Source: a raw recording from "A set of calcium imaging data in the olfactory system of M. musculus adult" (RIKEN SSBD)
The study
In vivo two-photon GCaMP imaging of sensory neuron cell bodies, their axon terminals in glomeruli, and mitral/tufted cells, comparing activity during nasal airflow (natural breathing, artificial sniffing or continuous flow) and during odors at several dilutions.

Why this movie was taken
It is one full-field odor recording of the collection, in a living, tracheotomized mouse. GCaMP3 (brighter when calcium rises) is in mitral/tufted cells, inferred to be their dendrites in glomeruli. Odor: amyl acetate 1:100 (from the file name); onset about 55 s is inferred, not recorded, and offset is unknown. Artificial sniffing, one cycle per 0.6 s (inferred). Both panels show the same 509 x 509 µm field. Left: fluorescence, gray, fixed contrast. Right: dF/F against the 48-53 s mean, blurred: black no change, red +30%, yellow +80%, white +150% or more, blue -25%, cyan -50%. 88 frames, 0.429 s apart, 39.9 to 77.3 s of an 81 s recording, 3-frame running mean. No motion or bleaching correction; single sniffs are not resolved, and flicker or banding may be aliasing.

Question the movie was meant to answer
Does mitral/tufted calcium signal change before, during and after the odor period, and if so where, when and in which direction?

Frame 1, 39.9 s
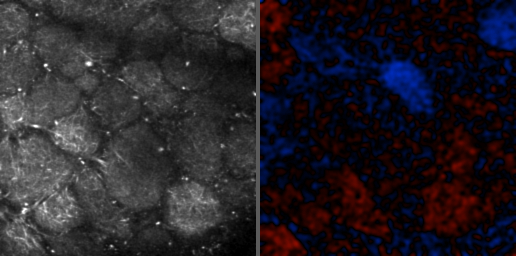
The glomerular layer of the olfactory bulb is resting between odors here, but it is not silent. Each rounded territory, roughly 40-170 µm across, is a glomerulus packed with GCaMP3-filled dendritic tufts of mitral and tufted cells. Some tufts resolve as fine, bright filaments, and thicker processes run between glomeruli. The dark borders are probably unlabelled periglomerular cells and other tissue.

From other work, sensory axons expressing one odorant receptor converge on a glomerulus and release glutamate onto these tufts, while local interneurons inhibit both partners. Airflow alone can drive some receptor neurons, so artificial sniffing may impose activity without odor. Amyl acetate will test which glomeruli add excitation to that background and which are suppressed.

About 15 s before the inferred onset, calcium in the elongated upper-middle glomerulus and the top-right corner one is about 11-12% below its 48-53 s level, while several others sit slightly above theirs. These differences fill whole glomeruli, as expected if sister cells share input, whereas the fine mottling elsewhere is mostly noise. Baseline activity therefore probably wanders glomerulus by glomerulus, though sniff aliasing or slow focus drift could contribute. This first frame apparently averages fewer scans, so brief swings look larger in it. Because the reference comes later, a low value here means calcium will be higher then, not that these cells are being inhibited now.

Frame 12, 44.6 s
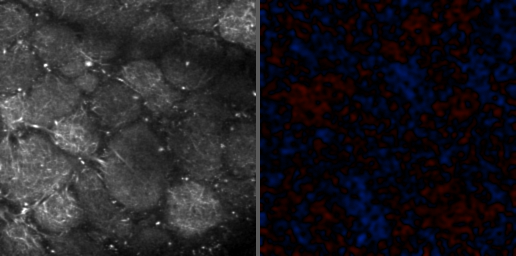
Mitral and tufted dendrites settle close to their pre-odor reference, with no sustained activation or suppression in any glomerulus. The two glomeruli that started 11-12% below it lose that deficit by 40.8 s. Recovery within a second weakens my earlier suggestion of slow focus drift, and the tuft filaments stay sharp and in place throughout.

What remains is weak and short-lived, mostly within 5-10%. The large glomerulus at the left edge rises slightly around 42.5-42.9 s and is back by 43.8 s, while a smaller neighbour dips at times. The elongated upper-middle glomerulus, one of the original pair, is faintly low again at 41.6 and 44.6 s but not at 42.5 or 43.8 s. Whole glomeruli shifting separately fits shared receptor input to sister cells, probably fluctuating with airflow. However, 0.6 s sniffs sampled every 0.429 s would alias to a cycle of about 1.5 s, so this could be sniff-locked calcium rather than slower spontaneous activity; the three-frame averaging would then hide most of its true size. Odor responses must exceed this small wandering to count.

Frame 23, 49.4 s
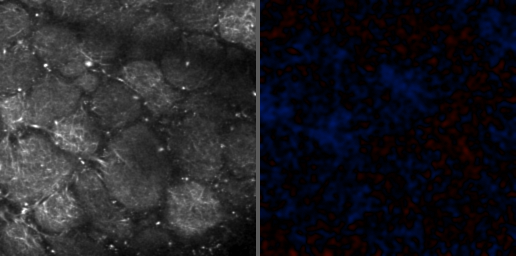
Mitral and tufted dendrites stay in their pre-odor state, and no glomerulus holds a rise or fall. The elongated central glomerulus goes from slightly low at 44.6 s to slightly high at 46.8 s and is low again at 49.4 s. The bright round glomerulus at lower right is raised at 47.6 s and below reference at 48.5 s.

New here is that neighbours shift together: at 48.5 s a band of glomeruli across the upper middle is weakly raised while two lower ones dip, and by 49.4 s several upper and left glomeruli are low. Reversal within a second, with sign depending partly on scan row, strengthens sniff aliasing as the explanation, since rows are scanned at different sniff phases. Airflow-driven receptor input probably gives each glomerulus a sniff-linked calcium rhythm, but shared spontaneous activity remains possible. Because 48.5 and 49.4 s fall inside the reference window, these lows cannot be read as inhibition.

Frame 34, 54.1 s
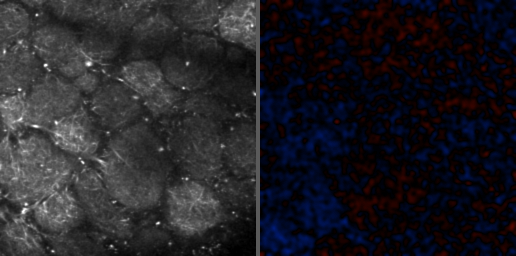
Mitral and tufted dendrites reach the last second before the inferred odor onset without any lasting change; each glomerulus only fluctuates weakly around its pre-odor level. The large glomerulus at the left edge is raised at 50.2 s, low at 51.1 s and partly low again at 52.4 s. At 52.4 s the dim glomerulus beside it is raised, but that rise has faded by 53.2 s.

Such side-by-side opposition, along a glomerular border and at the same scan rows, means row timing alone cannot set the sign, as I had leaned toward. Over the pre-odor period the swings recur about every 1.5 s, the beat that 0.6 s sniffs give at this frame interval. That rhythm carries roughly 60-75% of the variance in the elongated, top-right corner and round lower-right glomeruli. Much of the wandering is therefore sniff-locked calcium, probably driven by airflow on receptor neurons, and the preferred sniff phase differs between glomeruli. In other work tufted and mitral cells lock to different sniff phases (PMC7378796), so each tuft signal is a blend. Some glomeruli, such as the dim one, show little of this rhythm and probably add slower spontaneous changes.

At 54.1 s several lower-left glomeruli are low and upper-middle ones faintly high. This lies outside the reference window, but it is no stronger than earlier swings, so it is not yet evidence of odor-driven inhibition or excitation.

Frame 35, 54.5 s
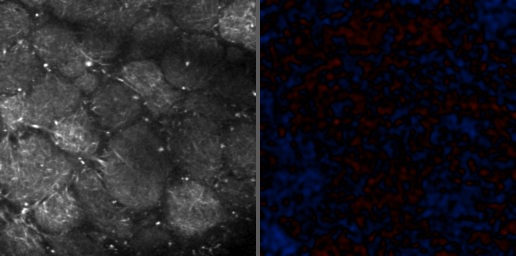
Mitral and tufted dendrites show no odor response yet; their glomeruli keep fluctuating weakly around the pre-odor level. The lower-left glomeruli that were low at 54.1 s are already recovering: the dip thins over the bright glomerulus near the bottom and its upper neighbours, but lingers in the large left-edge glomerulus and the bottom corner. Meanwhile calcium sags slightly in the bright round glomerulus at lower right, and the upper-middle rise stays faint.

A dip that fades in one glomerulus as another begins looks like the earlier sniff-linked or spontaneous swings, and argues against inhibition arriving with the odor. Because each frame averages three, neighbouring frames share most of their data, so persistence over 0.4 s is weak evidence of a sustained change. If the inferred 55 s onset is right, this is essentially the last pre-odor state, though odor must still travel to the nose and reach the receptor neurons.

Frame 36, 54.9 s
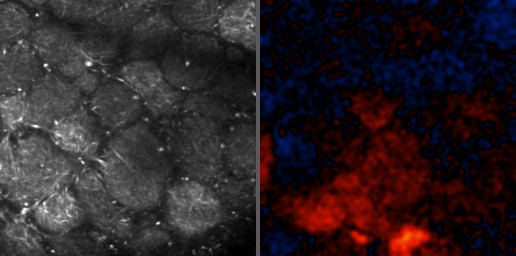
Mitral and tufted dendrites now respond in a subset of glomeruli, probably the first odor-driven excitation. Calcium is strongest in a small, dim glomerulus at the bottom edge, roughly +40%. It is up about 15-20% in the bright glomerulus near the bottom and its dim neighbour, and by under 10% in the large central glomerulus and the dim one above it. Most of these rises exceed the pre-odor swings and fill whole tufts, as expected if receptor axons release glutamate onto sister cells together.

At the same scan rows, the bottom-left corner stays slightly low and the bright lower-right glomerulus barely changes, so the input is selective. The quiet upper half is less telling: if rows are scanned top to bottom, the lower ones would catch a mid-frame onset first. Frame averaging also dilutes the amplitude and, if centered, shows the onset up to one frame early.

The upper-middle band turning weakly low, after being faintly high, matches earlier fluctuations and is not yet evidence of inhibition.

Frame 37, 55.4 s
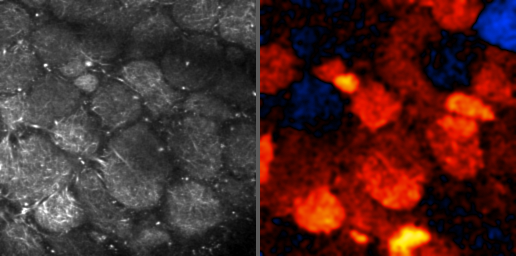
Amyl acetate now drives mitral and tufted dendrites across much of the field, with suppression alongside. The upper glomeruli that were quiet at 54.9 s have joined, which fits a mid-frame onset. The bottom-edge glomerulus reaches roughly +80-95%, and a small upper-left one goes from near baseline to about +65%, standing out even in raw fluorescence. Sharp borders between strong and weak neighbours suggest receptor-specific glutamate input. The large central glomerulus rises mainly in its lower part, about +35% against +15%, so it may hold unequally driven tufts or two abutting glomeruli, unless its lower rows were simply scanned later into the odor.

The bright top-right corner glomerulus falls about 20% throughout its tuft and visibly dims, beyond its pre-odor swings, while a glomerulus nearby rises. Reduced airflow-driven receptor input could cause this: in other work, calcium suppression in these cells nearly always came with less glutamate reaching them (PMC8059884). Inhibition by periglomerular or short-axon cells remains possible. Its faint low at 54.9 s may have been the start. Two weaker lows, only 3-5%, remain uncertain, and the round lower-right glomerulus still barely responds.

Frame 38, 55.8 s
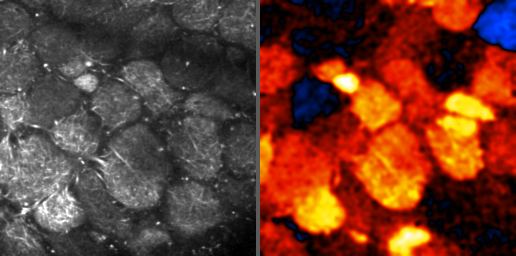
Mitral and tufted dendrites deepen the same odor response, with excitation growing in most glomeruli already active. The small upper-left glomerulus roughly doubles to about +140%, the bottom-edge one climbs to about +110%, and the right-hand pair nears +80-90%. Receptor axons are probably sustaining glutamate release over successive sniffs, but the three-frame average would turn even an abrupt rise into a ramp of this length.

The large lower-left glomerulus goes from about +10% to +30%, so it joins later or more weakly. The upper part of the large central glomerulus also catches up, weakening my suggestion of two abutting units, though the lower part remains stronger. A thick process crossing it brightens too, probably a mitral or tufted dendrite carrying calcium with its tuft.

Top-right suppression deepens slightly to near -25%. The dim glomerulus beside the strongest responder stays only about 5% low, within the range of pre-odor swings, so inhibition there is not established, while the upper-right low fades. The round lower-right glomerulus remains nearly unresponsive.

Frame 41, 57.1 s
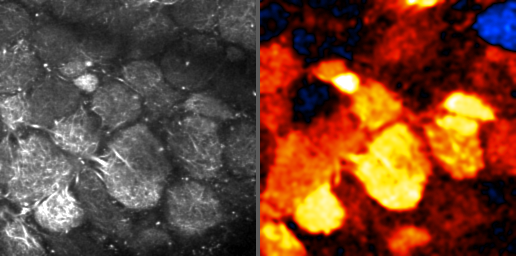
Mitral and tufted responses now diverge in time: some glomeruli build and peak while others shut down. The large central glomerulus climbs from about +50% to a peak near +95% at 56.7 s, then eases to +85%. It fills almost evenly, so I drop my suggestion of two abutting units. The bright glomerulus near the bottom also peaks then, near +110%. The bottom-left corner glomerulus, low at first, joins late and reaches about +75%, its filaments brightening, and the round lower-right one finally gains about 10-15%.

Early responders decline meanwhile. The elongated glomerulus above the central one and a top-edge glomerulus beside the suppressed corner return close to baseline by 57.1 s; the bottom-edge one more than halves, and a small one at the left edge falls from about +60% to +10%. Odor offset or bleaching cannot easily explain this while neighbours rise. Receptor adaptation or delayed inhibition, including periglomerular GABA acting on receptor terminals, probably truncates their drive.

Top-right suppression is deepest at 56.2 s, about -30%, and persists near -20%, making it sustained. The slight low beside the strongest responder shrinks although that responder stays at the display ceiling, so simple inhibition scaling with that neighbour looks unlikely.

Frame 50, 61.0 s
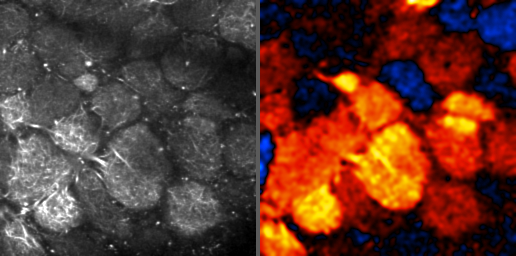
Mitral and tufted responses pass from build-up into slow decay, and some early responders swing into suppression. The small left-edge glomerulus, near +60% at its peak, falls below baseline by 58.0 s and holds near -18%. The elongated upper-middle one crosses below then too and holds at about -10 to -13%; the top-edge one beside the still-suppressed corner settles near -10%. Receptor adaptation alone could end their excitation, but going below baseline more likely needs loss of the airflow-driven input or delayed inhibition. An after-hyperpolarization is also possible.

Most other glomeruli sag without shutting off: the strongest responder drops from the display ceiling to about +80-85%, the central one to about +60%. The small glomerulus just left of the strongest responder and the bottom-edge glomerulus return near baseline. In the right-hand pair, the upper fades faster and becomes the weaker, so decay is glomerulus-specific.

Meanwhile the round lower-right glomerulus, recruited late, holds near +15%, and a dim round upper-right one slowly climbs from about +5% to +15%. These opposite trends argue against bleaching or simple odor offset, and suggest slow recruitment or disinhibition.

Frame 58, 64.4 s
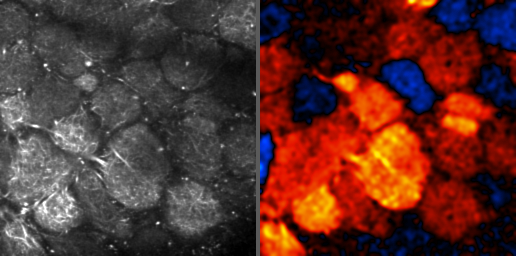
Mitral and tufted dendrites settle into a slow, partly adapted phase of the response, in which excitation fades unevenly while suppression holds. The strongest responder slips from about +85% to +60%, the right-hand pair weakens, and the glomerulus below it loses much of its modest rise. The central glomerulus dips around 62.3 s and recovers only partly, from about +60% to +50%, so its drive is more durable. GCaMP3 signals decay within about a second in other work (PMC4630588), so this excitation needs continuing input, probably from odor still reaching partly adapted receptors; after longer odor exposure, habituation here was traced to the receptor neurons (PMC4585128).

The top-left corner glomerulus is weakly low, about 6-8% from 62.3 s, returning to a small dip first seen at 57.5-59 s. The dim glomerulus beside the strongest responder is only about 5% low. Both changes are no larger than pre-odor swings, so new inhibition is uncertain; slower interneuron networks or reduced airflow-driven input could produce it. Bleaching could add to the lows, but the round lower-right glomerulus keeps its small gain.

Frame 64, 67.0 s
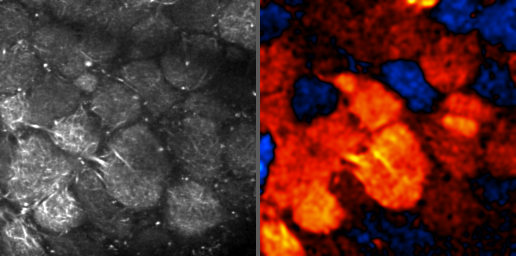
Mitral and tufted dendrites stay in the slow, partly adapted phase: most excitation ebbs gently and suppression holds. The central glomerulus slips from about +50% to +45%, with a partial rebound at 65.7 s. The strongest early responder and the brighter glomerulus of the right-hand pair also lose a little, while the large lower-left glomerulus is nearly steady. Most receptor axons are therefore probably still supplying adapted input.

The thick process crossing the central glomerulus stays about 1.5 times as responsive as the surrounding tuft, and the two fade nearly in step. This cell may simply fire more than its sisters, or its solid dendrite may be less diluted by unlabelled tissue than the fine tuft.

The round lower-right glomerulus peaks weakly near +20% at 65.7 s and falls to about +10% by 67.0 s, which is within its sniff-linked swings. The modest dim responder below and left of the central one drops more clearly, from about +22% to +8% in one frame, more than twice its usual pre-odor swing. This could be the first loss of odor drive, or inhibition beginning there, while its neighbours still respond.

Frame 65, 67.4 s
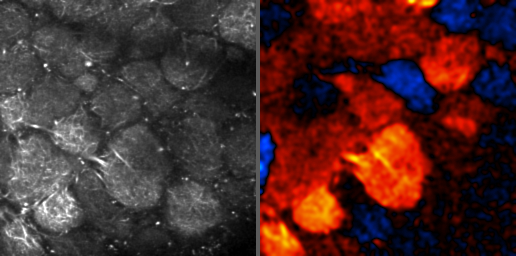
Mitral and tufted dendrites lose much of their excitation together in one set of glomeruli, the first broad sign of probable odor offset. The brighter of the right-hand pair falls from about +50% to +25%, its partner to about +10%. The strongest early responder and the glomerulus below it roughly halve, the large lower-left one drops to about +18%, and the round lower-right and right-edge ones lose nearly all their gain. These falls exceed the pre-odor swings, and averaging probably hides a steeper loss.

The central, bottom and bottom-left corner glomeruli keep nearly all their calcium, so receptor drive has not ended everywhere; they may clear odor or calcium more slowly.

Meanwhile the round upper-right glomerulus gains about 7%, and a top-edge one jumps from about +8% to +30%, while the weak lows beside the strongest early responder and in the top-left corner shrink. Release from inhibition could explain this, or an off-response. The elongated and top-right glomeruli stay suppressed, so inhibition has not lifted generally. A sniff-linked swing remains possible until the losses persist, but losses this large make it unlikely.

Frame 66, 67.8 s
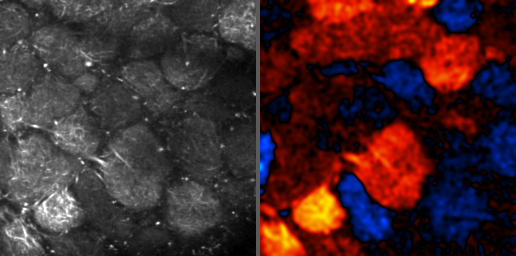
Mitral and tufted dendrites keep losing excitation, which strengthens odor offset as the explanation. The central glomerulus, which lagged a frame ago, falls from about +40% to +27%, fading across its whole tuft, with its thick process still the brightest part. The strongest early responder drops again to about +10%, and the glomerulus below it slips to or just under baseline. Staggered falls probably reflect receptor drive ending at different rates, with GCaMP3 decay and frame averaging smoothing them.

Suppression also redistributes. The top-right corner glomerulus returns near baseline after its long low, while the dim glomerulus between the central and bottom ones sinks to about -14%, and the round lower-right one and a right-edge one go 8-9% below reference. These may be post-odor inhibition, or withdrawal of airflow-driven input, but in the last two sniff-linked swings remain possible.

Against a simple shutdown, the bottom glomerulus gains about 12%, to roughly +65%, the upper-middle band rises slightly, and the top-edge glomerulus reaches about +40%, suggesting an off-response or release from inhibition.

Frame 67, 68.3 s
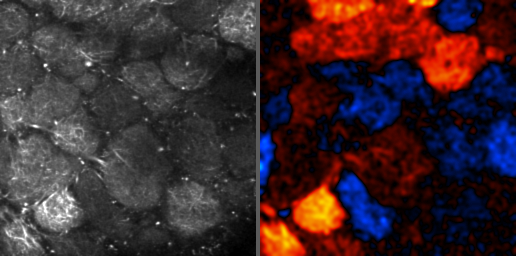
Mitral and tufted dendrites complete most of their shutdown in the central glomerulus, its calcium falling from about +27% to +7% across the whole tuft. Its thick process falls in proportion, so both probably followed the same ending drive. A loss this fast fits odor offset followed by GCaMP3 decay.

Around it, suppression spreads. The glomeruli above-left and to the right of the central one move to roughly -8 to -9%, the right-edge one deepens to about -17%, and the dim one between the central and bottom glomeruli stays near -15%. Post-odor inhibition or reduced airflow-driven input could explain this, but the round lower-right glomerulus is already recovering, so its dip looks transient.

The bottom and bottom-left corner glomeruli remain strongly active while the upper-middle band gains to about +20-25%, the round upper-right glomerulus to about +35%, and the top-edge one to nearly +50%, far above anything it showed during odor. Successive gains favor an off-response or disinhibition there, although averaging makes neighbouring frames overlap.

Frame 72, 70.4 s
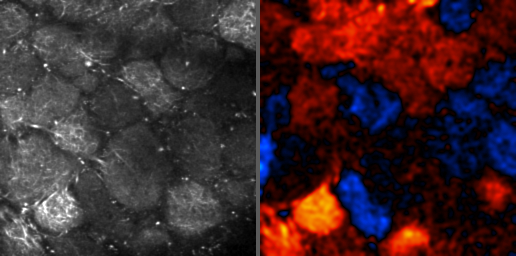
Mitral and tufted dendrites move into a post-odor phase in which different glomeruli switch on in turn, rather than all relaxing to baseline. The elongated upper-middle glomerulus, suppressed since about 58 s, crosses above reference by 69.1 s and holds near +13-15%, its tuft visibly brighter. The small, dim bottom-edge glomerulus, an early responder that had gone quiet, climbs again to roughly +45%, and a small lower-right one reaches about +25%.

These gains persist for several frames while the central glomerulus reaches baseline, so off-responses now look likelier than sniff-linked swings. Release from interneuron inhibition, or post-inhibitory rebound, fits the elongated glomerulus; returning airflow-driven input is an equally good possibility.

The rebounds are not synchronous: the large round upper-right glomerulus fades steadily from about +35% to +15%, the top-edge one halves, and the bottom-left corner also declines. Meanwhile the bright bottom glomerulus stays near +60% and its dim neighbour near -15%, so neither excitation nor inhibition has simply ended with the odor.

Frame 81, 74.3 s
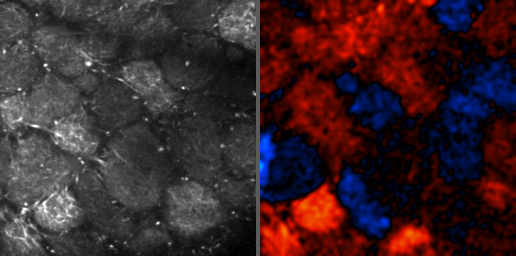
Mitral and tufted dendrites continue their post-odor phase, with most rebounds now subsiding while a few glomeruli cross below reference. The large round upper-right glomerulus loses its remaining +15%, mostly by 72.6 s, whereas the elongated one beside it peaks then, near +25%, before easing to about +15%. Its rebound carries a ripple of about 1.5 s, again the sniff beat, riding on a gain that has lasted several cycles, so an off-response or returning airflow-driven input remains the best reading. The bottom glomerulus declines from about +57% to +40%, and the two small late risers peak and weaken, as expected if residual drive or rebound is running down.

The large lower-left glomerulus, excited during odor, sinks to roughly -5 to -8% from 71.7 s and stays there as a whole; the stronger low beside it, near -24%, is the separate left-edge glomerulus suppressed since early in the odor. Delayed inhibition or adapted receptors responding less to clean airflow could explain the late low; bleaching alone cannot, because the right-edge glomerulus meanwhile rises from about -10% to +10%. The dim glomerulus beside the bottom one remains suppressed, only slightly less so, which shows that recovery is slow and glomerulus-specific.

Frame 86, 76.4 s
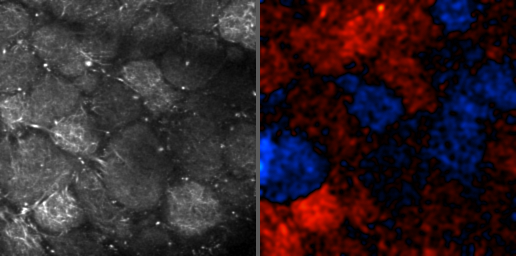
Mitral and tufted dendrites continue to recover glomerulus by glomerulus, and the dim glomerulus beside the bottom one finally loses its suppression. Its calcium climbs from about -8% through reference near 75.6 s to roughly +10%, and its filaments become easier to see. Meanwhile the bottom glomerulus eases from about +40% to +25%, and the small bottom-edge one drops from about +37% to baseline, mostly after 75.2 s. Falling lateral inhibition from these neighbours could have released the dim glomerulus, but during odor it was excited while the bottom one was even more active, so that link is weak. Airflow-driven input returning to its own receptors is at least as likely.

The large lower-left glomerulus goes the other way, deepening to about -10%, so its late suppression is still building some 9 s after the probable odor offset; the left-edge one beside it stays near -24%. The elongated glomerulus ripples around +10%, and lows of about 10% persist in the top-edge glomerulus beside the top-right corner and at mid-right. Opposite trends in adjacent tufts argue against bleaching as the main cause, and the field has not returned to its pre-odor state.

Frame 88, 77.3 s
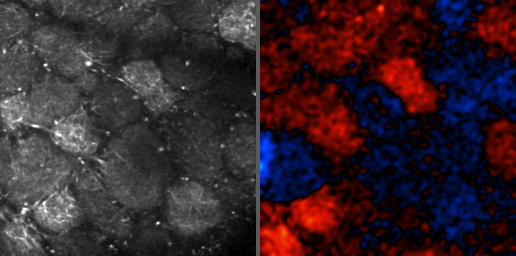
Mitral and tufted dendrites end the recording still displaced from their pre-odor state, with ordinary fluctuations now riding on the aftereffects. The elongated glomerulus, suppressed during odor, climbs from about +9% to +23%, and the once-suppressed bright top-right corner rises from near baseline to about +14%. They rise together, as they have on the 1.5 s sniff beat throughout, so this last step is probably one sniff-linked peak; the final frame also apparently averages fewer scans, which exaggerates it. What lasts is the elongated glomerulus's mean level, near +10-15% since about 69 s, which fits post-inhibitory rebound or returning airflow-driven input.

Two glomeruli left of the central one also rise, while the round lower-right one dips slightly and the large lower-left one recovers a little. Shifts this brief resemble the pre-odor swings, so they too are probably sniff-linked.

The bottom and bottom-left glomeruli remain about 25-35% above reference, and the left-edge one near -24%. Amyl acetate thus probably evoked both excitation and suppression, with glomerulus-specific timing and effects that outlast the likely offset; the recording stops before recovery.

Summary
Sensory axons expressing the same receptor drive the mitral/tufted dendrites of one glomerulus, while local interneurons inhibit them, so each glomerulus responds largely as a unit. From 40 to 54.5 s, calcium only wandered weakly, mostly within 5-10%. Much of this recurs every 1.5 s, the beat expected of 0.6 s sniffs at this frame interval, so airflow probably drives it. Excitation appeared at 54.9 s in lower glomeruli and spread across much of the field by 55.4 s, while the top-right corner glomerulus fell to about -30% at 56.2 s.

Responses then diverged. The central glomerulus peaked near +95% at 56.7 s, whereas the elongated and left-edge ones were briefly excited and then suppressed from about 58 s. Most excitation decayed slowly to 67 s, probably through receptor adaptation. Many glomeruli dropped between 67.0 and 68.3 s, the probable odor offset, some 12 s after onset. A top-edge glomerulus, the upper-middle band and the round upper-right glomerulus rose as others shut down, and the elongated one rebounded above baseline by 69.1 s. The lower-left glomerulus became weakly suppressed late, about -10%, and several tufts were still displaced at 77.3 s.

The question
Yes: calcium changes in both directions, glomerulus by glomerulus. Before odor, swings are small and reverse within seconds (44.6-54.5 s). During the inferred odor period, most glomeruli rise (54.9-57.1 s) while the top-right corner falls, and the elongated and left-edge ones fall after their rise (61.0 s). Afterwards, most excitation ends (67.4-68.3 s), new rises and lows appear, and some last to 77.3 s.

Two repeats of this odor in the same field give nearly the same maps during and after odor (correlation mostly 0.9 or more) but not before it. The main rises, suppressions, off-responses and late lows are therefore locked to the stimulus, not chance or sniff aliasing. Limits remain: odor timing is inferred, frame averaging blurs onsets by up to a frame, and without a clean-air trial an effect of switching airflow cannot be excluded.

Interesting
1. The elongated and top-right corner glomeruli share a strong sniff-linked rhythm (correlation about 0.5-0.8 before odor in each trial). Both are suppressed during odor, and the rhythm then shrinks, by about 30-45% in the elongated one and 20-25% in the corner, and returns afterwards. Odor probably reduces their airflow-driven activity; whether at the receptor neurons or by inhibition is open. Other work found less glutamate input in nearly all suppressed glomeruli (PMC8059884). Pausing airflow, and imaging glutamate or receptor axons, would test it.

2. A top-edge glomerulus jumps from about +8% to +48% within 1.3 s as others shut down (67.0-68.3 s), and the upper-middle band and round upper-right glomerulus rise too. The rise recurs in both repeats, so its link to offset is fairly secure. The last two already crept upward during odor, which suggests slow recruitment as well as an off-response. Varying odor duration with recorded valve timing, then blocking GABA receptors locally, would separate these.

3. The dim glomerulus beside the bright bottom one is excited during odor, drops below baseline at offset (67.8 s) and recovers near 75-76 s, similarly in all three trials. Lateral inhibition from its neighbour is a poor explanation, because that neighbour was most active while the dim one was excited. Post-odor loss of its own receptor drive seems likelier, with low confidence. Imaging its receptor axons, or stimulating the neighbour optogenetically, would test it.

